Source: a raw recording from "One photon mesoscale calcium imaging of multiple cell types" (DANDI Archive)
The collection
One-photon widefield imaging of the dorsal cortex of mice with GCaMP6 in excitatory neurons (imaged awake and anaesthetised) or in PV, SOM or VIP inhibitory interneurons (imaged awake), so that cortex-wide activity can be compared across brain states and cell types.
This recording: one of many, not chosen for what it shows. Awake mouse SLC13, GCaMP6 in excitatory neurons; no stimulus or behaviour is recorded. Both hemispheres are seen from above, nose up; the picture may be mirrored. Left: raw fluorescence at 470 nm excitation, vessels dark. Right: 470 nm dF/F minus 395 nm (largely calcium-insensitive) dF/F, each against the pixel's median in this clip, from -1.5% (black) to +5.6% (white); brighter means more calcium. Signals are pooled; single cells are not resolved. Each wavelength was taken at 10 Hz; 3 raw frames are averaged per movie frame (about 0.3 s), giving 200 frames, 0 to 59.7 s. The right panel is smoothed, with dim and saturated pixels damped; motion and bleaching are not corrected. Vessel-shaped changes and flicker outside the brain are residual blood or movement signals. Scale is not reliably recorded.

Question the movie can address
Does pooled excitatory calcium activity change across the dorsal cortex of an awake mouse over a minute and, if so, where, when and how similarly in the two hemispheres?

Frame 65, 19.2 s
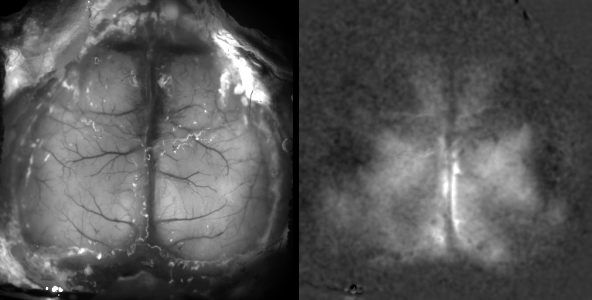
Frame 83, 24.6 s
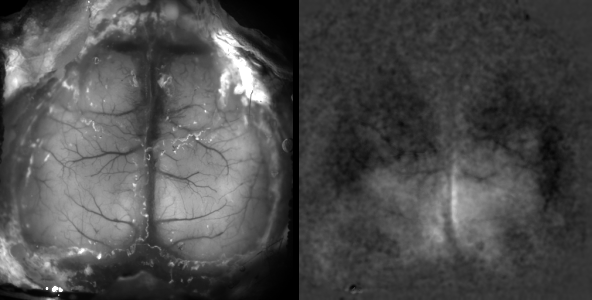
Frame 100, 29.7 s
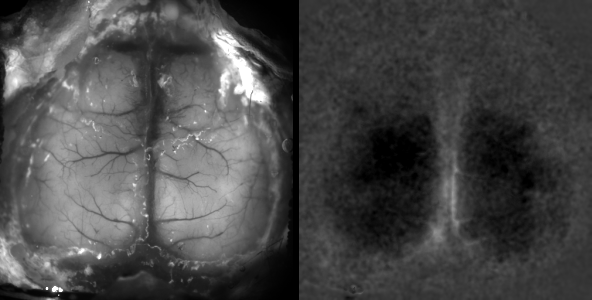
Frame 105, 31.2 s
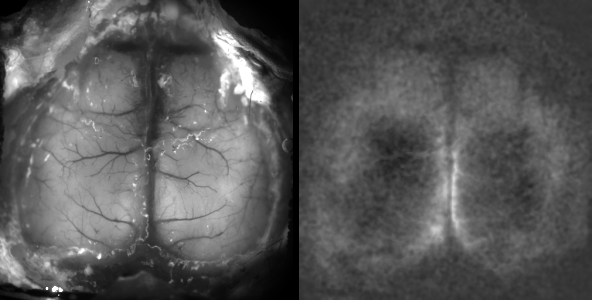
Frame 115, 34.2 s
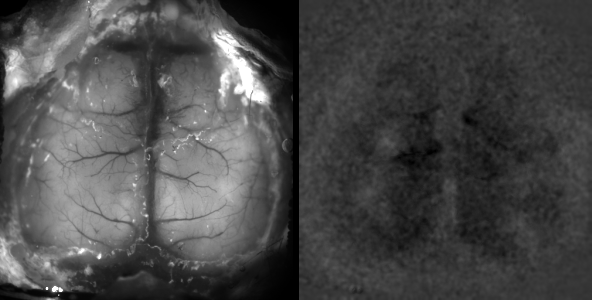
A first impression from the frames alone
Territories engaged in the active state later become paired, well-bounded lows inside an active rim. Seen: from about 28.2 s paired lows form in cortex that was raised during 10-24 s. By 29.7-30.6 s they are deep and well bounded, especially medially, and at 31.2 s a raised rim surrounds them. The notes report the 395 nm reference within about 0.5% of its median in the somatosensory core at 29.7 s, so a leftover blood-volume excess does not readily explain the low. Inference: this could be a post-activity undershoot, through adaptation, local inhibition or withdrawn thalamic input, that scales with earlier engagement. A delayed oxygenation change affecting the two wavelengths differently could mimic it.

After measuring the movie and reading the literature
Paired cortical dark patches follow the earlier blood signal
After one bout of activity in one mouse, two matching patches of touch cortex looked darker than the cortex around them; they lay where the blood-sensitive signal had changed most rather than where nerve-cell activity had been strongest, the bright ring around them was a cortex-wide rise, and the one comparable bout in another mouse showed no such patches.

What cannot be settled comes first. This is 1 event in one mouse, with no GFP control, oxygenation measurement or behaviour record, and the 1 comparable bout (SLC02) showed no low, which counts against every account that predicts one, including mine.

During about 10-24 s somatosensory, parietal and visual cortex brighten in the corrected signal, while the 395 nm reference falls by several percent in the same cores, as expected if blood volume rises. From about 27 s two mirror-image somatosensory patches are darker than their surroundings. That part of the first reader's observation is right.

Three parts need changing. Depth: the bout lifts the clip median, so quiet cortex already looks low; against later quiet the core is 0.57% down. Rim: between frames 103 and 105 all 8 sampled regions rise by 1.1-1.6%, cores included, and contrast does not change. Engagement: over all engaged pixels the low is -0.05%, or -0.02% if engagement is taken from the first 0.6 s of the bout, before 395 nm fell.

The patches match the earlier blood signal better. Pixels with a large blood dip but less activity are low (-0.53%); those with strong activity but less dip are raised (+0.44%). The low's relation to the dip, given activity (0.84), exceeds all 22 quiet or pre-bout windows. Lateral raw correlations with activity are negative, down to -0.62, but 2-9 of 22 such windows are as negative, and they vanish or reverse given the dip. The maps share the 395 nm channel, so this separation is imperfect.

Measurements against blood: the raw correlation (0.73) barely beats quiet windows (0.71); no 395 nm weight removes the core's own deficit; the contrast needs a weight of 1.7 where 0.2-1.3 was measured; and SLC02's pixels with the largest dip were not low afterwards. A lagging oxygenation change could answer the first three, since locomotion raises oxygenation and oxygenated blood absorbs more at 470 nm, but that is untested. A real state-linked decrease is possible; retrosplenial/midline signal stays up until 34 s.

Could processing produce it? Partly. Subtracting 395 nm with weight 1 and referring to a clip median that includes the bout set the displayed depth and boundary; three-frame averaging and smoothing could not create it, and choosing a one-minute excerpt leaves one bout. The nearest work opened, PMC10120783, already reports below-rest activation on motorised stopping. What is left as new is small and unproved.

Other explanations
Change of behavioural state, with really lower somatosensory activity while something else continues (about 0.3). For: retrosplenial/midline signal stays high until a step down at 34 s, so the low lies within a longer episode; similar core-rim patterns recur in quiet, e.g. at 42 s; its absence in SLC02 is natural if behaviour differed. Against: no behaviour record; midline signal is partly vessel-shaped and steps at both wavelengths.
Post-activity neural undershoot scaling with earlier engagement (about 0.1). For: core 0.57% below quiet at every 395 nm weight, 1.4-1.6% below pre-bout; raw lateral r=-0.51 to -0.62; against a pre-bout reference the raw r is -0.38 overall and -0.63 laterally; the bout-onset map, before 395 nm fell, gives -0.46 and -0.53 laterally. Against: 2-9 of 22 quiet windows are as negative; with the 395 nm dip held constant the relation is +0.14 to +0.63 for the onset map and -0.01 to +0.64 for the whole bout; engaged pixels as a whole are not low; not seen in SLC02.
Movement, focus or display alone (about 0.1). For: the subtraction and clip median do shape the picture; vertical shifts of about 0.1 px in the bout. Against: 0.02 px or less at the low, broad symmetric shape, little clipping.

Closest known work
Nearest: PMC10120783 (opened in passages), widefield GCaMP6f in locomotion. Same: S1 largest in steady walk; activation falls below rest on stopping motorised walking. Different: those decreases are largest in peripheral nodes; after spontaneous stopping anterior M2 rises; no S1 low scaling with earlier activity in passages read. Left as new: only an unreplicated, small, well-bounded S1 low of unproved cause.
PMC12119086 (passages): GFP alone changes at locomotion onset by nearly as much as calcium indicators, and isosbestic correction is hard to do accurately. Same confound; no paired lows in passages read.
PMC6893036 (passages; abstract): locomotion raises oxygenation in locomotor areas; 470 nm is absorbed more by oxygenated blood. No GCaMP.
PMC11785022 (passages): stimulus-evoked blood-volume undershoot.
PMC10764905 (passages): same strain and wavelengths, regression instead of plain subtraction.
PMC8608657 (passages): blood artefact removal in widefield imaging by PCA/ICA.

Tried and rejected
Raw active-versus-low correlation (-0.46): both maps share the clip median; replaced by low minus quiet. Effect of including medial cortex: lateral masks do give negative raw values, which vanish or reverse given the 395 nm dip. Block-bootstrap CI alone (0.63-0.80): too generous, so compared with 22 quiet or pre-bout windows. Zero-lag 395 nm scaling as the whole explanation: rejected. A measured 395 nm weight: core slopes 0.64-1.28, vessel mean 1.25, parenchyma 0.82, vessel-minus-parenchyma 0.24 (r=0.37); inconsistent, all below the 1.7 needed. Movement as sole cause: rejected. Core-rim minima in the other movies come from other events and were not used as replicates. Positive control: the pipeline detects the active-state rise in SLC13 and SLC02.

